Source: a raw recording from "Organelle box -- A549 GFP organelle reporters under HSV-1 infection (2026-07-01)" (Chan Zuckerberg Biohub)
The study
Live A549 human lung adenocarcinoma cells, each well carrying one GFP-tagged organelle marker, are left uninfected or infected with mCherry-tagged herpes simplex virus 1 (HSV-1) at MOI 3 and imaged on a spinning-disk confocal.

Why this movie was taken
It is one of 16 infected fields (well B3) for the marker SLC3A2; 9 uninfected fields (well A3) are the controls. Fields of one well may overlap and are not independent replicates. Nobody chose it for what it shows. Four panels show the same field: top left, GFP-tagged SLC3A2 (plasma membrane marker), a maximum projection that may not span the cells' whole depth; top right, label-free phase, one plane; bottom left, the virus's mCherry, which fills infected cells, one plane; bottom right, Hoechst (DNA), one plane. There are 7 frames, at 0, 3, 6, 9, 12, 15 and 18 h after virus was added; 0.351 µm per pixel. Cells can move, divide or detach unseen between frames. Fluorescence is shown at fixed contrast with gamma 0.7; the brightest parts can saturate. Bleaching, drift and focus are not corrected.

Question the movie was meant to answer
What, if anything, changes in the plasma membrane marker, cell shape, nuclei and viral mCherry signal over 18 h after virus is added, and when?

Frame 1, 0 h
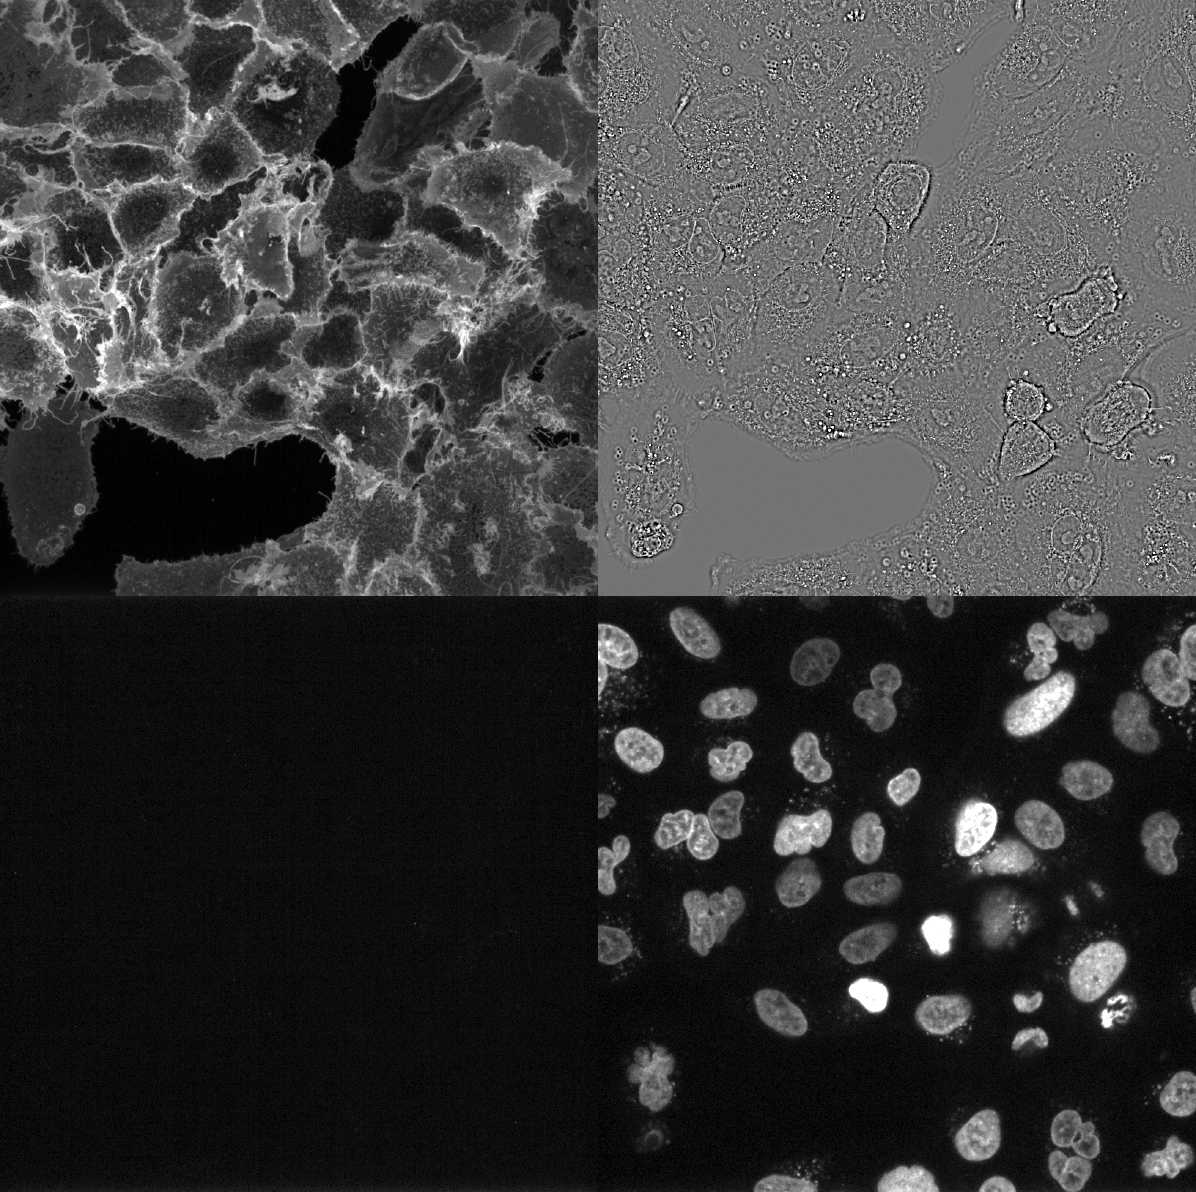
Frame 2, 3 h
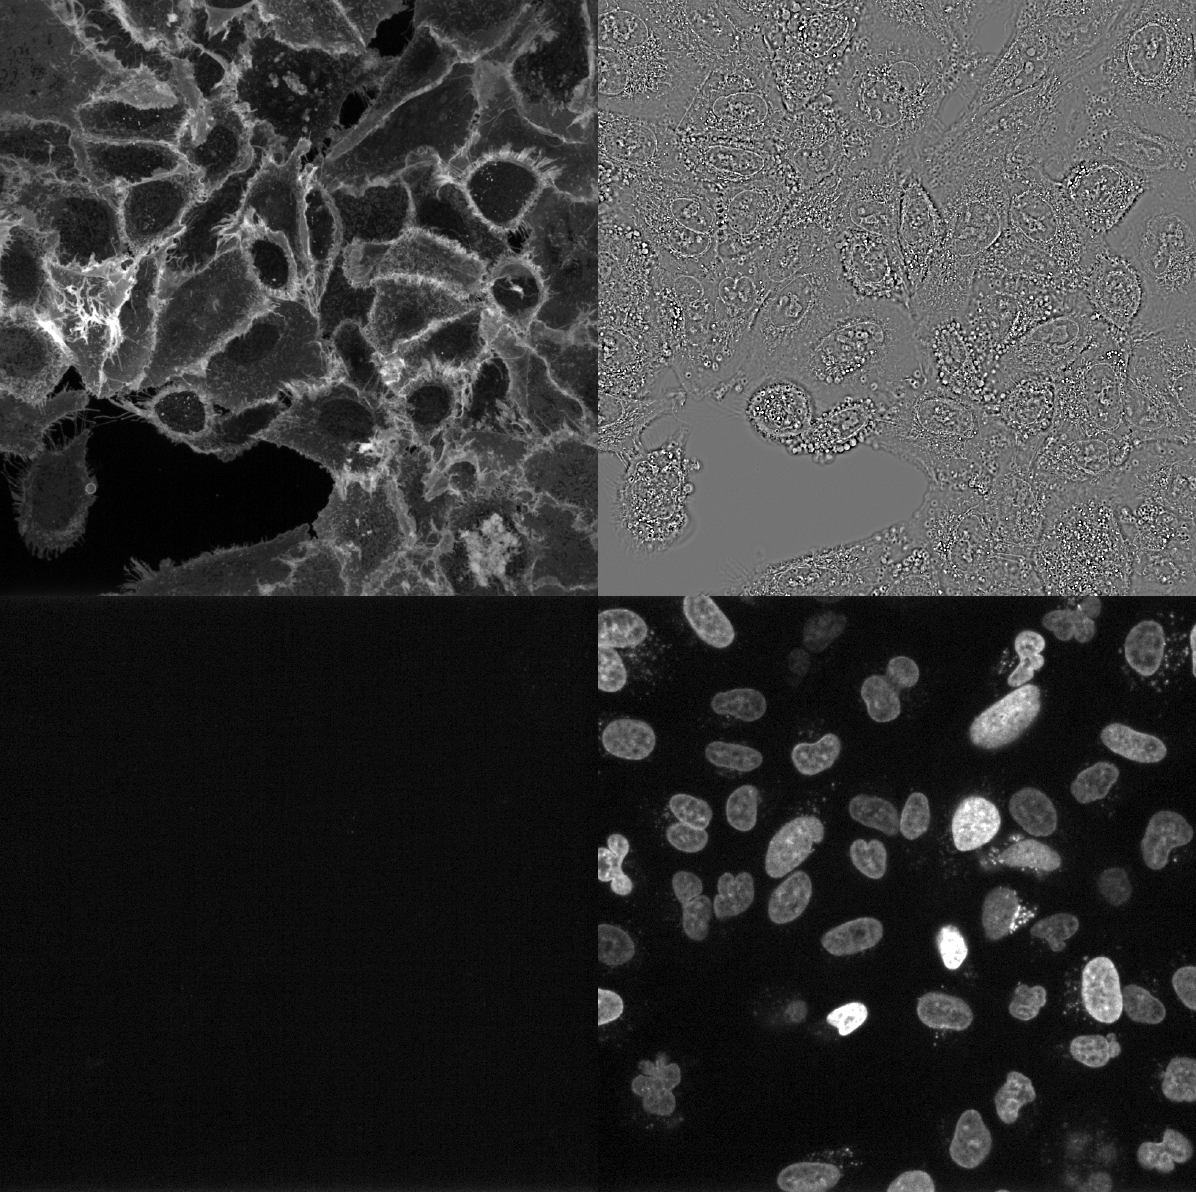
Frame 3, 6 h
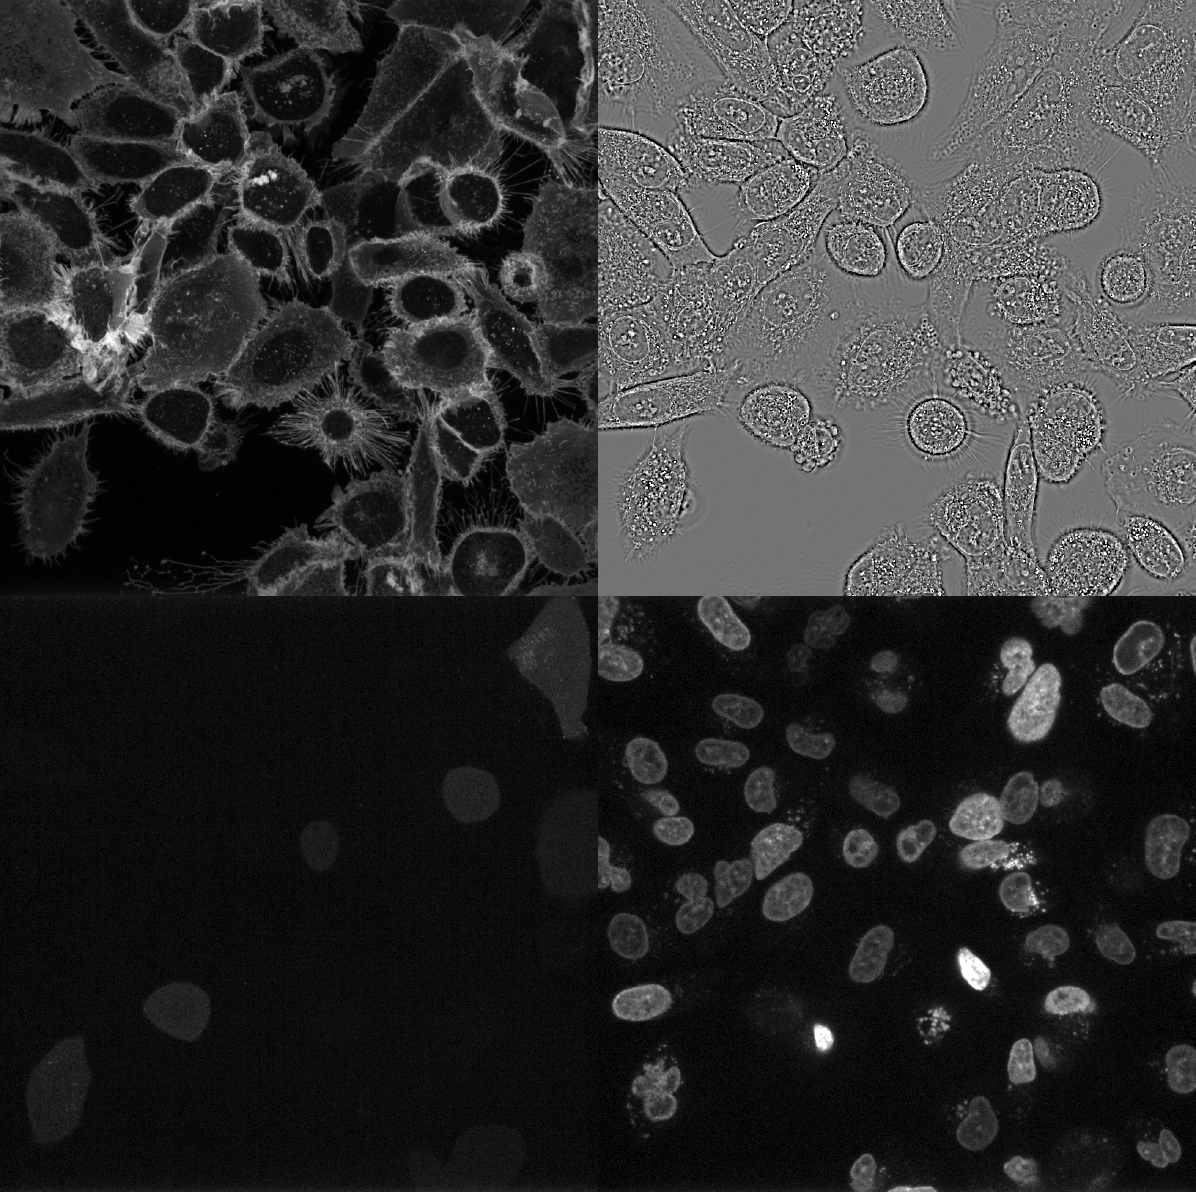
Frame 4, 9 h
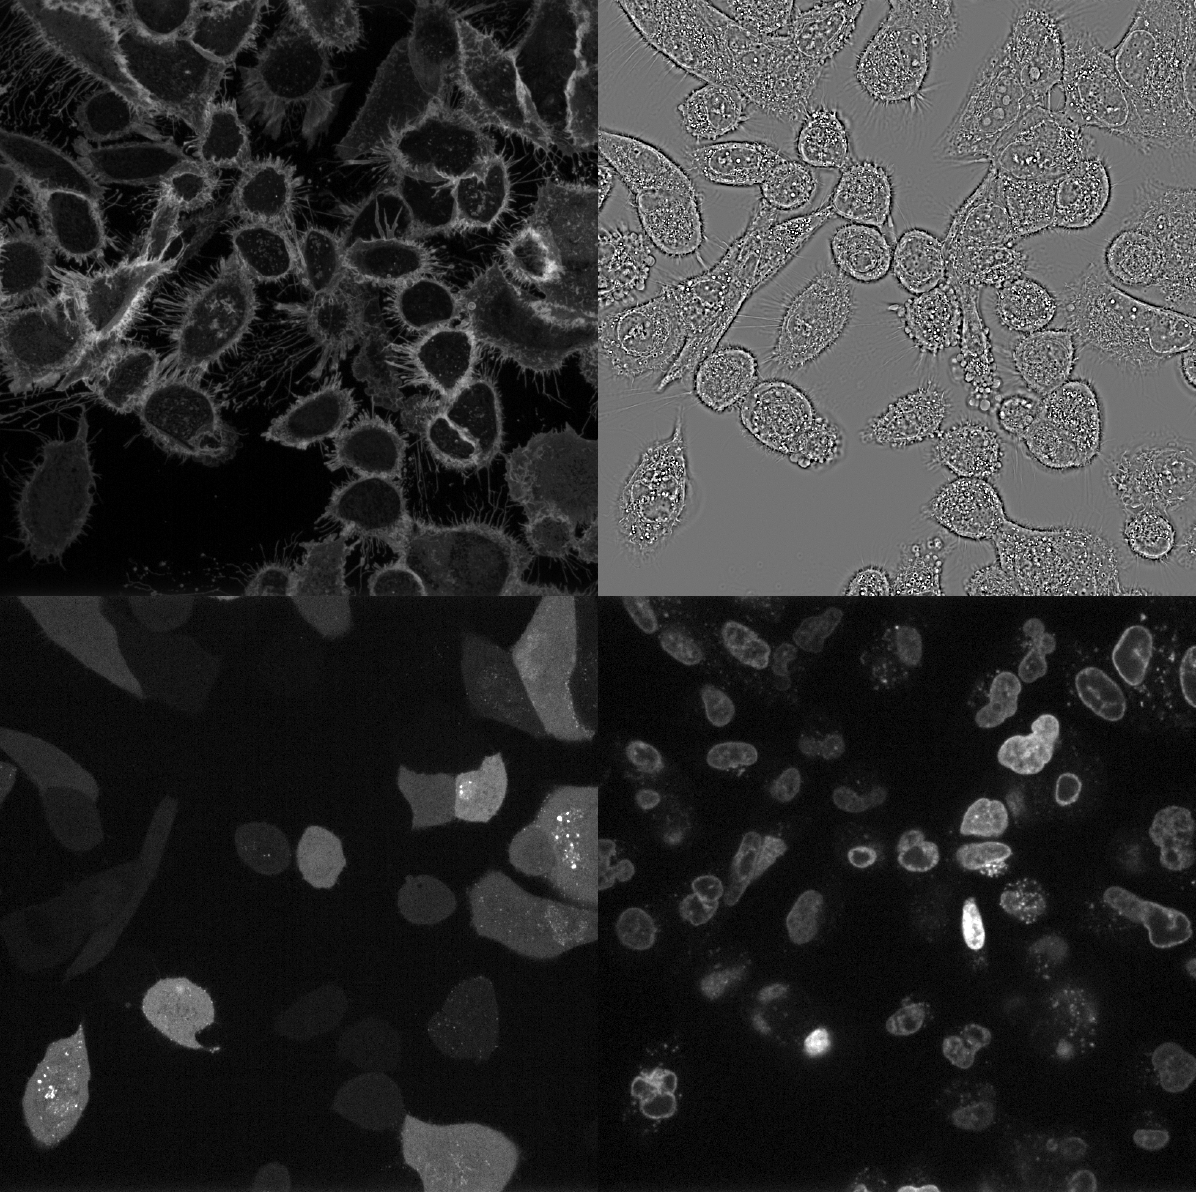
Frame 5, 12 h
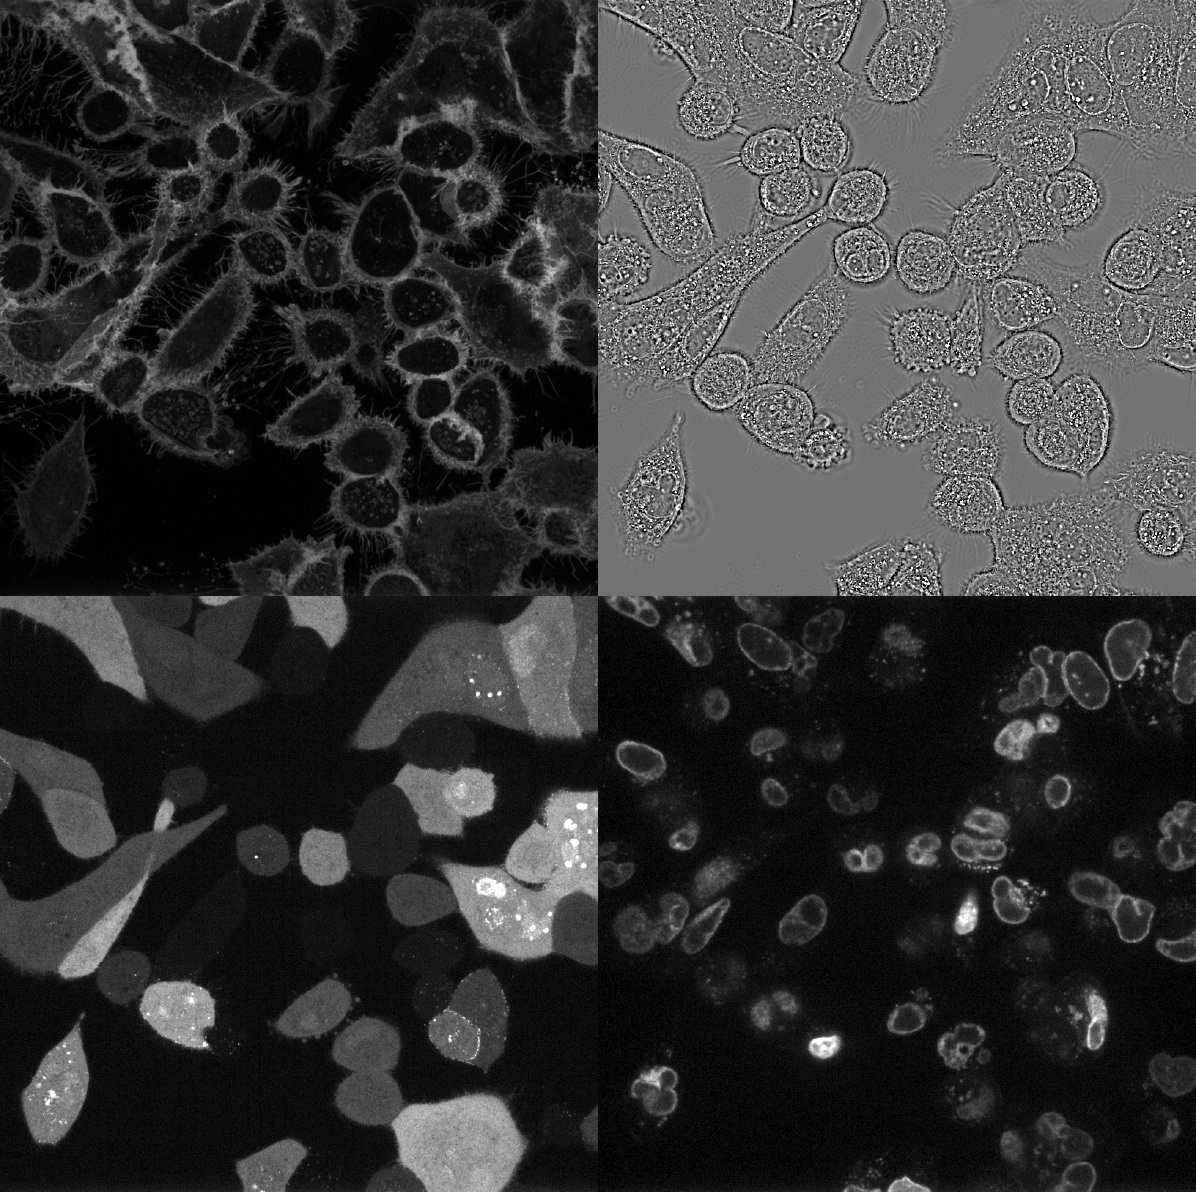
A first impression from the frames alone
SLC3A2 falls across the sheet before most cells show viral reporter. Frames: SLC3A2 over cell-covered area drops to about 80% at 3 h and 50% at 6 h. mCherry is essentially absent at 3 h and weak in only seven or eight cells at 6 h. The fall then slows and levels near 30% while mCherry is still rising. Two other infected fields show the same early fall, and three uninfected fields do not. Rounding moves membrane out of the projection, but a flat isolated cell also dims by over a third by 6 h. Known: incoming tegument proteins, such as the vhs RNase, and immediate-early proteins act before a reporter protein matures. Inference: an entry or very early viral effect may lower an amino-acid transporter and integrin partner in nearly every cell. Loss of GFP synthesis from the tagging construct is an alternative, as is a difference between the two wells.

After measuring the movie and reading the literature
Membrane marker fades before viral reporter shows up
In herpes-infected lung cells the fluorescent surface protein SLC3A2 roughly halves in the images within six hours, before most cells show the virus's red reporter, but cells are pulling in and rounding up at that time and flat projected images cannot tell lost protein from moved membrane.

The decisive tests cannot be run on these files: total GFP per cell from full stacks, a mock-inoculated well, inactivated virus and antibody labelling. A maximum projection can itself produce part of this fall, and whole-sheet averaging mixes membrane loss with shape change. Patches were hand-placed.

SLC3A2 (CD98hc) partners amino-acid transporters and integrins. Its GFP signal does fall before most cells show viral mCherry. After undoing display gamma, mean GFP over covered area at 6 h is 0.50, 0.56 and 0.60 of its start in 3 of 3 infected fields, against 0.94-1.08 in 3 of 3 uninfected fields. That makes bleaching unlikely. With the frame edge excluded, detectable mCherry covers none of the field at 3 h and 8-10% at 6 h. But this is one infected and one control well.

The meaning is less clear. The large step, 3-6 h, is when the sheet retracts: cells round, leave fibres, and interiors go dark. The flat cell offered as an escape from this problem is itself mCherry-positive at 6 h and contracting. All 5 control patches measured at 6 h also fell (0.64-0.88), and only 8 of 15 infected patches fall below that range. Smooth membrane separates the wells at most cut-offs, but at the strictest the main field shows no fall and one control does. A real loss of surface GFP is plausible, not shown.

Does the fall precede infection? All 11 patches without mCherry at 6 h had dimmed, to a median of 0.57, against 0.78 in 4 positive ones. Six of the 11 are clearly mCherry-positive by 18 h, so for them the reporter lags and cannot mark the start of infection. Two stay near background to 18 h though they dimmed; three lost identity. These two fit a very early effect, abortive infection, a response to neighbours or a well-level change equally well. Hoechst falling in parallel in infected fields keeps a well-level change alive, although uneven dimming argues against gain alone.

The record reports no such result. The nearest paper opened, PMC7539533, found 121 plasma membrane proteins more than two-fold down at 6 h, mostly without matching whole-cell loss. So early surface loss is known in kind; what is left is a live time course for SLC3A2, whose entry in the supplementary tables I could not check. Summing the existing GFP stacks per cell through 6 h is the cheapest next test.

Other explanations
1) Geometry and projection depth alone (about 25%). For: timing of rounding; in main the lowest GFP quartile falls most (0.36 against 0.69 for the 99th percentile at 6 h); control patches also vary down to 0.64. Against: smooth patches fall more than controls at three of four cut-offs.
2) Well-level optical, stain, focus or medium effect (about 12%). For: Hoechst falls in parallel, median nuclear intensity in main 56.6, 47.3, 29.1 at 0, 3, 6 h, in B3_10 56.8, 37.8, 25.0, controls much less through 6 h; a GFP-bright ring beside the isolated cell falls from 125 to 94 by 3 h (not a proven standard); the two persistently mCherry-poor cells dim too. Against: uneven dimming (0.36-0.83 at 6 h) is not one gain change; chromatin change or nuclei leaving the single plane could explain Hoechst. No mock-inoculated well is described.
3) Photobleaching: under 3%; controls filmed at the same frame spacing keep or gain GFP.
4) Entry or tegument-triggered removal of SLC3A2 in most cells: 10-20% as a contributor (overlaps with the best explanation). For: no relation to mCherry level, and cells L and M. Against: 3 h change is small. Not separable here from early viral gene expression or a response to neighbours.
5) Lost synthesis by host shutoff: compatible as the protein-loss part; untested.

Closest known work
Nearest, opened: PMC7539533. HSV-1 in HaCaT cells, MOI 10, plasma-membrane proteomics at 6 h: 121 annotated plasma membrane proteins fell more than 2-fold; only 9 of them also fell more than 2-fold in whole-cell lysate, so sequestration was suggested; several SLC proteins fell in a pUL56-dependent way. Same: broad, early surface loss of about 2-fold by 6 h. Differs: other cells, no live imaging, no reporter timing. SLC3A2 and CD98 did not come up in the passages returned; supplementary tables that may list it were not available. What is left as new is only a live SLC3A2-GFP time course against a reporter, with mechanism unknown.
PMC7273502 (opened at search terms only): HSV-1 in ARPE-19; most pronounced impact on plasma membrane proteins, all downregulated; SLC3A2 not in the passages returned.
PMC13644772 (opened at search terms only): pUL56 removes ion channels from neuronal surface; no SLC3A2 passage returned.
PMC10950026 (abstract only): nectin1 downregulation; whether incoming gD suffices or ICP0 is involved is disputed.
PMC7925104 (abstract only): vhs acts on RNA after entry.
PMC12669767 (abstract only): TXNIP drives LAT1-4F2hc endocytosis in quiescence, a non-viral route.

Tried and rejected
Bleaching (controls stable). Saturation. One global gain loss as sole cause, though a partial contribution remains because Hoechst falls too. The isolated flat cell as a pre-reporter case: rejected at 6 h. Hand patches as proof: weakened by control patches. Smooth-membrane measure: useful at CV 0.15-0.25, fails at 0.10. Nucleus-by-nucleus Hoechst: too noisy, masks merge. mCherry-positive areas had no lower mean GFP than negative areas at 9-12 h; bleed-through was not tested. Earlier red-area figures included an edge strip and were redone without it. My first wording that dimmed negative cells were already infected was narrowed to 6 of 11.

